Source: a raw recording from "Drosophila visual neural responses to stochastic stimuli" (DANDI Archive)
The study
The authors manipulate ion channel expression in single cell types of the Drosophila motion-detection circuit, to ask how the timing of excitatory and inhibitory inputs sets the speed tuning of the direction-selective T4 and T5 cells. Mi1 is one of the excitatory medulla inputs to T4.

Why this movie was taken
It is one of many recordings collected to measure the visual responses of individual cell types with and without such manipulations. It was not chosen for what it shows and may be uneventful. A living female fly carries RNAi against the glutamate-gated chloride channel (GluCl) in Mi1. Mi1 neurons in the optic lobe express GCaMP6f (greyscale, brighter when calcium rises), imaged by two-photon at 930 nm. One panel. The session used visual stimuli, but what was shown during this clip, and when, is not stored. The clip is an excerpt (raw frames 9051-9830 of 11576), 4 raw frames averaged per movie frame, about 0.31 s apart, 0 to 59.69 s, assuming 13 Hz (the series header says 3 Hz, taken to be an error). Averaging may hide fast changes. Stored frames appear already motion-corrected, so black margins and jumps can occur; bleaching is uncorrected. Stripes or uniform flicker are probably stray stimulus light. Contrast is fixed; 1 px smoothing; scale and orientation are unknown.

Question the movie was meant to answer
How does calcium in Mi1 neurons with GluCl RNAi vary over time during visual stimulation, if it does, and where?

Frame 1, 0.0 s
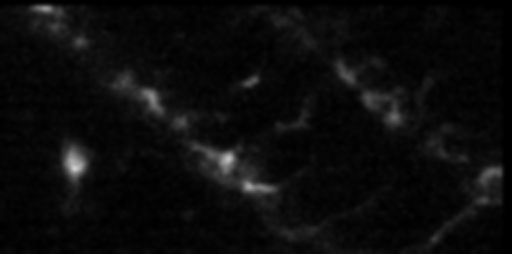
Mi1 neurons are columnar cells of the medulla, roughly one per point in visual space. From a cell body in the outer rind, each sends an axon inward with arbors in layers M1, M5 and M9-10, where its cholinergic output excites T4. Their main input, L1, releases glutamate in darkness. GluCl can turn that glutamate into chloride-mediated inhibition, so brightening silences L1, relieves Mi1 and lets its calcium rise. The knockdown need not abolish this: in other work, Mi1 lost its ON response when GluCl was lost throughout its expression pattern, but kept it, not significantly different from controls, when GluCl was knocked down in Mi1 alone, and the GABA receptor Rdl also contributed (PMC6845231). The recording asks what calcium signalling is present here.

Here the Mi1 arbors form two roughly parallel, beaded bands, probably two medulla layers cut obliquely, with faint neurites running between them as stretches of axon passing through the optical plane. The swellings along the bands are probably synaptic varicosities. An isolated, compact bright body lies beyond one band; it could be a soma or a piece of arbor. GCaMP6f is brightest in a few varicosities and that body, and dim in the thin neurites, but one frame cannot separate high calcium from more indicator or thicker neurite in focus. This is therefore a reference state, with no response yet shown.

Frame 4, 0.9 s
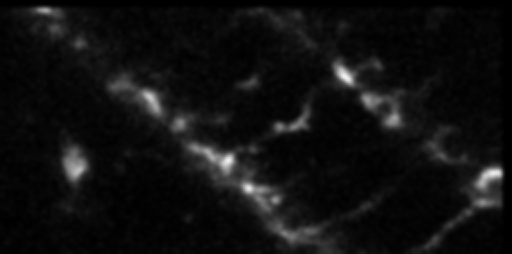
Several Mi1 neurons raise their calcium together. GCaMP6f changes little until about 0.6 s, then climbs within roughly one averaged frame in varicosities of both arbor bands and in the thin neurites between them. The rise is uneven: the arbors at the far end of one band, a small process between the bands and the compact body do not join it. Background also stays dark, which argues against stray light. A slight focus shift may explain early changes in shape, such as a bead appearing beside one band, but less easily the later brightening of structures already in view.

Probably a shared visual input depolarised these columns, and the graded voltage spread along each axon, opening calcium channels in both arbor layers. This would suit an ON response surviving GluCl knockdown, but stimulus timing is unknown, so neither its polarity nor its cause is established. The compact body's lack of a rise fits a soma, though it could be an arbor of an unstimulated column.

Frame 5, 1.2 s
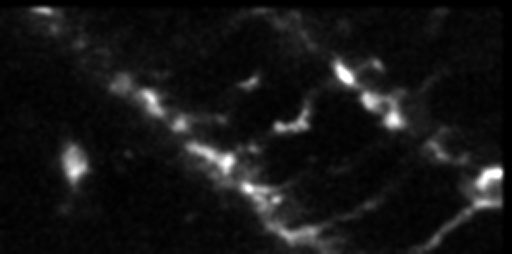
Calcium keeps climbing in Mi1, and now almost every stretch of arbor in view takes part. The rise is steepest in the band farther from the compact body, whose varicosities gain roughly 40 to 80% within one averaged frame, as do the looped arbor at its end and the axon running from it. The nearer band is still rising too, by 20 to 50%, most in its thin end and least in its strongest varicosities. The small process between the bands, which had not joined earlier, now brightens by more than half, so some neurites lag by about a frame.

Because arbor and adjoining axon rise together, depolarisation has probably spread through that cell rather than staying at one synapse. The smaller gain in the nearer band's strongest varicosities may reflect a higher resting signal, different calcium channel density or clearance, or columns receiving less of the light change. A small focus shift could contribute, but it less easily explains brightening across many varicosities of largely unchanged shape. The compact body now gains about a third as well, one frame behind the first arbors, so it is not silent. The upper end of the nearer band stays flat.

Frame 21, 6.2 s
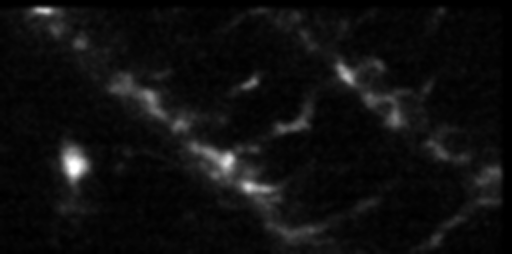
Calcium in Mi1 stays raised for about five seconds, with brief shared dips, then drops sharply in most neurites, chiefly between 5.8 and 6.2 s. The looped arbor behaves a little differently: it sags by about a third by 2.8 s, recovers by 5.2 s, and has already lost nearly half its signal by 5.8 s, before the farther band's varicosities and the process between the bands fall by about 40%. Most of the nearer band falls by a similar amount, and only its strongest varicosities keep most of their signal.

The shared fall in arbors and axon suggests that several cells repolarised, closing calcium channels while pumps and exchangers cleared calcium. Declining excitation, GABA or residual GluCl could each do this; without stimulus timing they cannot be separated.

The compact body has risen with a delay and goes on climbing until about 5.5 s, then loses only about a sixth of its signal as the arbors drop, so a general loss of excitation light is unlikely. It may be a slowly handling soma or an arbor with different input. Its core is too bright on this display to show its full peak.

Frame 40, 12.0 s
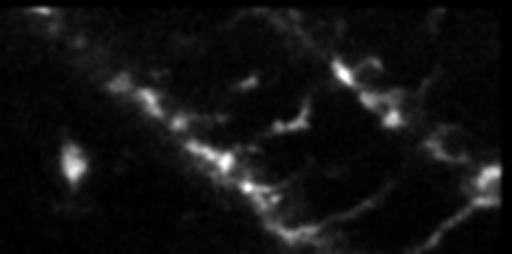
Mi1 neurons enter a second episode of raised calcium after about four and a half quiet seconds. From 6.2 to 10.5 s most arbors stay low, apart from a one-frame flicker near 8.6 s. At 10.8 s the looped arbor and its axon, the farther band's varicosities, the process between the bands and much of the nearer band brighten in the same averaged frame, several of them nearly doubling. The signal sags at 11.4 s and is higher again by 12.0 s, including in the nearer band and its neurite. Most outlines hardly change, so a focus shift is an unlikely cause of the main rise, and the recovery rules out bleaching as the main reason for the earlier fall.

A new shared depolarisation probably reopened calcium channels in many columns at once. The onset comes about ten seconds after the first, which could reflect a repeated stimulus but does not establish one. The sag dims the whole plane mildly, including the compact body, so brief movement of the tissue may contribute to it.

The compact body dims by 8.0 s, does not respond in the first half second of the new rise and has only begun to brighten by 12.0 s, as slow somatic calcium or a delayed input would predict. The upper end of the nearer band instead brightens in the quiet phase and is dim again by 12.0 s.

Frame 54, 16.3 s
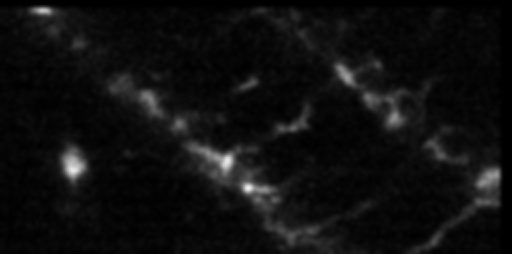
Mi1 calcium peaks around 12.6 s, stays raised with several brief dips, then falls across both arbor bands between 15.7 and 16.3 s. The deepest dip comes at 15.1 to 15.4 s, when the farther band's varicosities, the process between the bands and the looped arbor lose much of their signal; most partly recover for one or two frames before the closing fall of about a third. A few varicosities of the nearer band stay fairly bright, and the looped arbor and its axon, already lowered, change little at the end.

The shared fall suggests that the cells repolarised together, probably because a common excitatory drive ended; calcium channels then closed and clearance won. Both raised episodes last roughly five seconds and begin about ten seconds apart, which strengthens the case for a repeating stimulus, such as alternating light and dark epochs. The compact body dims with the arbors at 13.2 and 15.1 s although it normally follows them slowly, so those brief dips probably include small movements of the tissue through focus. In the closing fall it loses only about a tenth. Stimulus polarity, and so any preserved ON response, remains unproven.

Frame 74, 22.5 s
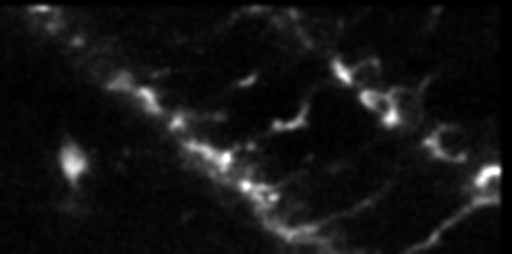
Mi1 neurons enter a third episode of raised calcium, after both arbor bands lose more signal and stay low until 20.3 s. At 20.6 s varicosities of both bands, the looped arbor and the process between the bands brighten together, many of them doubling within one averaged frame. The signal sags at 21.2 s, wavers, and is higher again at 22.5 s. The three onsets, near 0.9, 10.8 and 20.6 s, fall ten seconds apart, which strongly suggests a periodic stimulus, perhaps alternating light and dark, that repeatedly depolarises these columns. The similar return of signal also argues against lasting loss of indicator or responsiveness.

The small beads beside the nearer band reappear in the same frame as this rise, so they are probably thin processes made visible by calcium, although a change of focus could also contribute.

The compact body dims to its lowest during the quiet phase, gains part of its signal at 20.6 to 20.9 s, dips with the arbors and climbs slowly to 22.5 s. It therefore follows the same cycle but more slowly, as a soma might, although a delayed input remains possible. Response polarity is still unknown.

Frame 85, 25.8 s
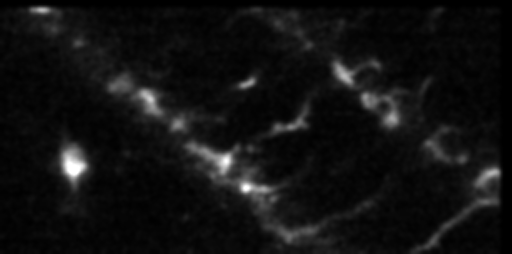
Mi1 neurons reach the height of their third calcium episode between 23.1 and 25.2 s, with a partial dip around 23.7 to 24.3 s, then fall together by 25.8 s. The looped arbor drops first and most, losing nearly half its signal in about half a second; the farther band's varicosities, the process between the bands and the nearer band's thin end and beads lose about a third or more, while its strongest varicosities scarcely change. The fall comes about five seconds after onset and ten after the second episode's. It probably marks repolarisation, with clearance overtaking calcium entry.

The dip has no clear counterpart at a fixed point of the earlier episodes, and the compact body dips with the arbors, so movement of the tissue is at least as likely as structure in the excitation.

The compact body holds its raised level as the arbors fall, supporting a slow or delayed signal and arguing against a general loss of excitation light, although its core is too bright on this display to show its exact level. A small focus shift may add to the dimming, because the beads beside the nearer band give way to a thin process at 25.8 s.

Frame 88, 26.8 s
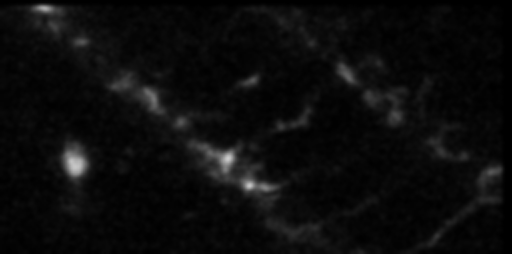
Mi1 calcium completes its decline as the third episode ends, with clearance outpacing entry. Most of the loss in the looped arbor, its axon, the farther band's varicosities and the process between the bands is over by 26.2 s, within about half a second of the start of the fall, which is close to the speed expected of GCaMP6f itself after calcium channels close. A few strong varicosities of the nearer band keep nearly all their signal until 26.5 s, and its upper end does not fade, so a general drop in excitation light does not explain the fall.

The compact body declines gradually after 25.8 s and then loses a quarter of its signal between 26.5 and 26.8 s. That last step affects the arbors and the strong varicosities in the same frame, so it probably includes a small focus change rather than calcium removal alone. The body's slower decline over the whole fall still extends its lag to the falling phase, as expected of a slowly clearing soma, although its core may have been too bright on this display to reveal an earlier decline. Delayed input also remains possible.

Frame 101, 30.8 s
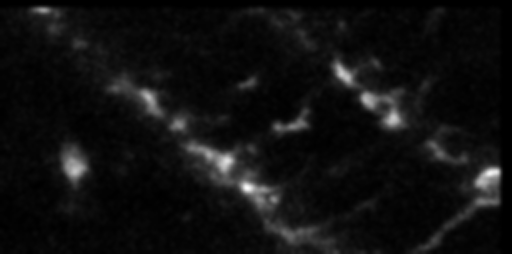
Mi1 neurons begin a fourth episode of raised calcium between 30.2 and 30.8 s, again about ten seconds after the previous onset, so the periodic-drive explanation gains support. The looped arbor, its axon, the farther band's varicosities, the process between the bands and much of the nearer band brighten together, many by half or more in the last averaged frame. The nearer band's upper end stays dim, so the columns or layers in this plane still differ in their response.

Before this onset, calcium settles at a low but uneven level. Arbors recover partly at 27.4 s, dip at 28.0 s, flicker up near 29.5 s and dip again at 30.2 s. The compact body also rises and dims around the last two of these, so they may be partly brief focus or excitation changes, and the last dip could exaggerate the rise. The body recovers only modestly while the looped arbor far exceeds its earlier level, so a real calcium rise remains likely.

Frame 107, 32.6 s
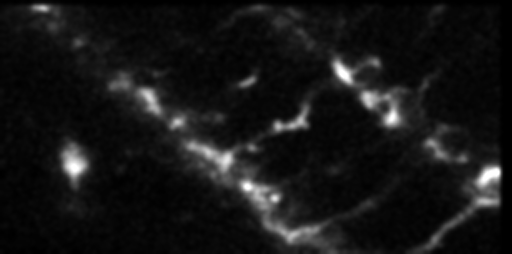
Mi1 calcium stays raised in the fourth episode but fluctuates: the farther band and the process between the bands gain a little more signal overall at 31.1 s, dim at 31.4 to 31.7 s, recover by 32.0 s and are brightest at 32.6 s. A similar sag came about half a second after onset at 11.4 and 21.2 s. It could be a brief transient before a sustained response, or movement of the fly when the stimulus changes; the compact body dims with it by about a tenth, which favours movement as part of the cause.

The renewed rise probably reflects stronger depolarisation spreading along the axons, since thin neurites brighten with the varicosities. The process between the bands now shows a fine link toward the nearer band, as expected of one axon crossing layers. The nearer band's upper end changes little.

The compact body recovers with the arbors, and many fine neurites sharpen together at 32.6 s, so focus or excitation probably contributes. Its slower climb, still unfinished two seconds after onset, fits a slower signal.

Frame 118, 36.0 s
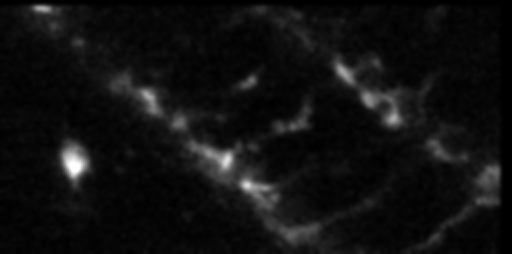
Mi1 neurons end their fourth calcium episode, first with a slow, fluctuating decline and then an abrupt fall. From 32.6 to 34.8 s the looped arbor and the farther band's varicosities lose signal, with brief recoveries such as one at 34.5 s. The looped arbor recovers slightly at 35.4 s, then dims sharply by 36.0 s together with its axon and the process between the bands. The slow phase could be adaptation or waning drive. The fast one probably marks repolarisation as excitation ends, with channel closure and clearance acting within about half a second.

The fall comes roughly ten seconds after the previous two, again about five seconds after onset, so a cycle with equal high and low halves is likely. The brief dips before it fall at no fixed point shared with the earlier episodes.

The nearer band's strongest varicosities persist and the compact body loses only about a tenth of its signal, arguing against a general loss of excitation light and restoring support for its slow, lagging signal. Whether the high phase follows light or dark remains unknown.

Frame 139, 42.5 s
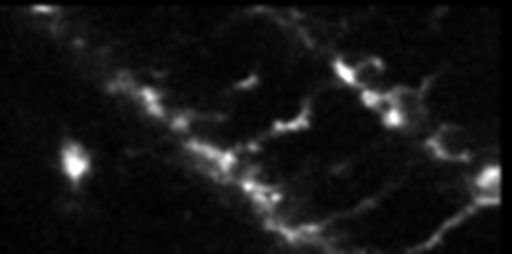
Mi1 neurons enter a fifth episode of raised calcium, beginning at 40.6 s and strong by 41.2 s, again about ten seconds after the last onset and about five after the preceding fall, which further supports periodic drive. The looped arbor, its axon, the process between the bands and one varicosity of the farther band rise most steeply, and the nearer band rises with them. Neighbouring varicosities in the farther band start from a higher level and gain less, about 40% by 41.2 s. After a shared sag at 41.5 s they are much brighter at 42.5 s, with the rest of their band. Their smaller first step could reflect columns with offset receptive fields, slower local calcium entry, or their brighter quiet level.

During the quiet phase, calcium flickers up at 38.2 to 39.1 s, then sinks to a low around 40.3 s, just before onset. A similar low occurred at 30.2 s. Stimulus-locked inhibition is possible, but the compact body dims in the same frame, so an optical effect remains possible.

The compact body dims after the arbors. It is half recovered by 40.9 s, almost with them, but reaches full brightness only by 42.5 s, so it is slower rather than silent at onset.

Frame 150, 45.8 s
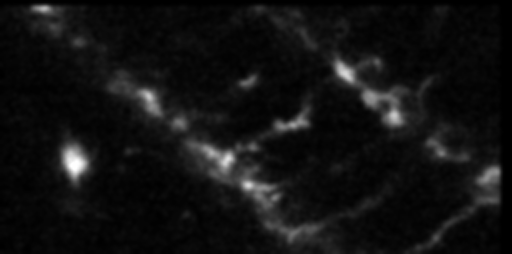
Mi1 calcium stays raised until about 45.2 s, then drops in many neurites by 45.8 s, closing the fifth episode. Falls now recur about every ten seconds, and this one again comes about five seconds after onset, as expected if a shared, periodic excitatory drive ends and the cells repolarise. The looped arbor loses the most, about a third in half a second, while its axon, the curved process beside it and the farther band's varicosities also dim. Calcium entry has probably fallen below clearance, but much signal remains outside the loop, so the decline is incomplete.

Before this, calcium sags moderately between 42.8 and 44.0 s and returns close to its peak at 44.9 s. The dip at 42.8 s is shared by the compact body, so movement of the tissue probably contributes; the later part is small and does not show that the excitation itself is structured.

The compact body stays bright as the arbors begin to fall, keeping its lag and arguing against lost excitation light, although its core may be too bright on this display to show a small change. Response polarity remains unresolved.

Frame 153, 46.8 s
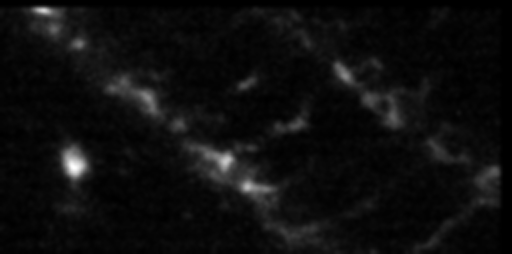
Mi1 calcium continues to fall as the fifth episode ends, and the loss now spreads from the looped arbor to the other arbors. The loop and its axon, which began to fade first, keep fading. The farther band's varicosities, the process between the bands, the curved process and much of the nearer band hold most of their signal until 46.2 s, then lose a quarter or more in the next averaged frame and sink further by 46.8 s. Excitation has probably ended, so clearance outpaces calcium entry. The loop's lead of about half a second may mean that its column loses excitation earlier, through an offset receptive field, or that it clears calcium faster.

The nearer band's strongest varicosities dim by only about a quarter, and those toward its upper end brighten. That argues against a simple loss of excitation light. It could reflect opposite-phase input to other columns, but the compact body also loses its tapered outline and about a fifth of its signal, so a small focus shift is also plausible.

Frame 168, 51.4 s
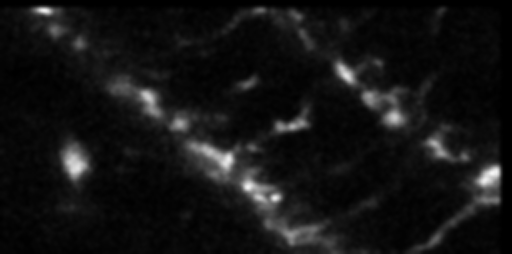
Mi1 neurons enter a sixth episode of raised calcium between 50.5 and 51.4 s, again about ten seconds after the last onset, as expected of periodic excitation. The first rise comes at 50.8 s, sags at 51.1 s as in several earlier episodes, and goes higher by 51.4 s. The looped arbor and its axon, the curved process beside the loop, the process between the bands and the nearer band's beads and thin end rise well above their quiet levels. Calcium entry through depolarised axons again outpaces clearance. One strong varicosity of the farther band only regains its 49.8 s level, and the nearer band's upper end changes little, so responses remain uneven.

Before this, the arbors rebound briefly at 47.4 s, but the compact body and the nearer band's upper end brighten too, so optics probably contribute. A second flicker at 49.8 s coincides with haze beside the body, again suggesting a focus shift.

The compact body dims through 48.9 to 50.5 s and has regained roughly half of its swing by 51.4 s, while several arbors are already near their peak, keeping its lag.

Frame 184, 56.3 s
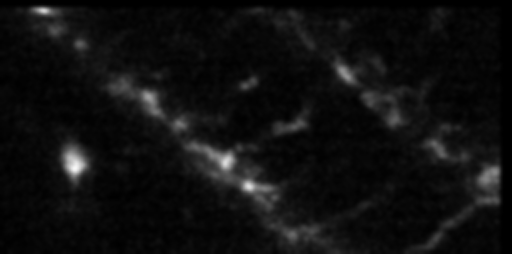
Mi1 calcium peaks near 52.0 to 52.6 s, sags unevenly during the raised phase, then falls in many neurites by 56.3 s, closing the sixth episode. The farther band's varicosities and the process between the bands decline from about 53 s onward, while the looped arbor, the curved process beside it and parts of the nearer band stay raised. This could be adaptation or waning drive that differs between columns. Almost all arbors dim at 55.1 s, recover at 55.7 s, and then fall together by 56.0 to 56.3 s, so the final loss of excitation looks shared rather than staggered.

The compact body peaks with a delay, by about 52.3 s, but then declines by a third before the closing fall and changes little during it. This time it does not outlast the arbors. The nearer band's upper end brightens as the body and farther band fade, so a slow drift in focus may contribute to this uneven plateau. The nearer band's strongest varicosities persist through the closing fall, which makes lost excitation light an unlikely cause of that fall.

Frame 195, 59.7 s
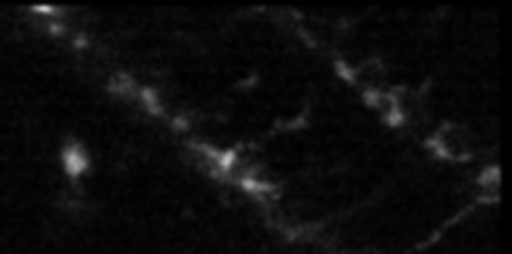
Mi1 neurons settle into the low-calcium phase after their sixth episode. Signal in both arbor bands and the neurites between them falls by 57.5 s, briefly rebounds at 57.8 s, then sinks again and stays low to 59.7 s. Clearance probably exceeds calcium entry without the shared excitation. Brief flickers have occurred at various points of the quiet phases, near 8.6, 29.5, 39.1, 47.4 and 49.8 s, so this one is not clearly tied to the cycle. The compact body recovers much less than the arbors at 57.8 s, which argues against excitation light alone, although haze beneath it suggests a focus change.

The nearer band's strongest varicosities now dim but remain brighter than their neighbours, and the compact body goes on declining slowly, as a slowly handling soma might, although this decline began before the arbors fell. No seventh onset appears, as expected if the next is due near 60.7 s.

Mi1 cells with GluCl RNAi thus show repeated, uneven calcium responses. Without stimulus timing or controls, neither their polarity nor the knockdown's effect can be determined.

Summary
Mi1 neurons carry graded signals from L1 to T4 through arbors in several medulla layers; depolarisation opens calcium channels, and pumps and exchangers then clear the calcium. GluCl helps convert L1's glutamate into inhibition and so into an ON response, but in other work knocking GluCl down in Mi1 alone left its ON response not significantly different from controls, and GABA receptors also contributed (PMC6845231).

Here Mi1 calcium alternated between raised and low phases of about five seconds each. It rose near 0.9, 10.8, 20.6, 30.8, 40.6 and 50.8 s and fell near 6, 16, 26, 36, 46 and 56 s, staying low to 59.7 s. Most arbors and neurites roughly doubled or tripled their signal, and arbor and adjoining axon rose together, so depolarisation probably spread through whole neurites. The compact body followed the same cycle more slowly, by about half a second. Brief dips and flickers were shared across most of the plane, including the compact body, and did not recur at fixed times during the plateaus, so movement of the tissue probably explains many of them. Repeated recovery argues against bleaching as the main cause. A periodic visual stimulus is the likeliest driver: a rhythm of about ten seconds also appears in parts of another recording from this fly and in other flies of this study. This remains an inference.

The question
Partly answered. Mi1 calcium does vary, in six episodes ten seconds apart. The low state is seen at 0.0 and 59.7 s, raised states at 12.0 and 30.8 s, and an incomplete fall at 45.8 s. Changes are strongest, about two-and-a-half- to threefold, in the farther band, the looped arbor, the process between the bands and the nearer band's beads and thin end. They are weaker, about one-and-a-half-fold, in the nearer band's strongest varicosities, slower in the compact body, and slightly reversed at the nearer band's upper end. Some fine outlines also change between phases, so focus shifts may distort local amplitudes. Without stimulus timing, the movie cannot show that vision drives the episodes or whether they follow light or dark; published Mi1 responses to five-second flashes make light the better guess (PMC6845231). Without matched controls, it cannot show what GluCl knockdown changed.

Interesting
1. The compact body rises and falls more slowly than the arbors (still bright at 45.8 s, still dim at 30.8 s), as if it smoothed the same signal over about one second. It could be a soma with slow calcium handling or an arbor with delayed input. The lag is seen in most episodes, though in the sixth the body dimmed before the arbors, and its core is clipped on this display. A z-stack tracing its neurite and faster imaging aligned to stimulus onset would test this.

2. The nearer band's upper end is brighter late in the low phase than in the raised phase, by about a fifth in most cycles (compare 0.0 and 59.7 s with 12.0 and 30.8 s). Some columns or layers may be inhibited while others are excited. Confidence is low, because focus could shift with the cycle and this region also brightens slowly over the recording. Receptive-field mapping alongside a calcium-independent red marker would separate these.

3. The looped arbor reaches its raised level early, sags before the end and often falls first, whereas the farther band's varicosities tend to climb for a second or two and then hold. Columns may see the stimulus at slightly different times, or adapt differently; in other work control Mi1 calcium peaked at light onset and decayed to a plateau within two seconds (PMC6845231). The difference is modest. Light steps in control and knockdown flies, with voltage imaging and GABA-receptor block, would test it.

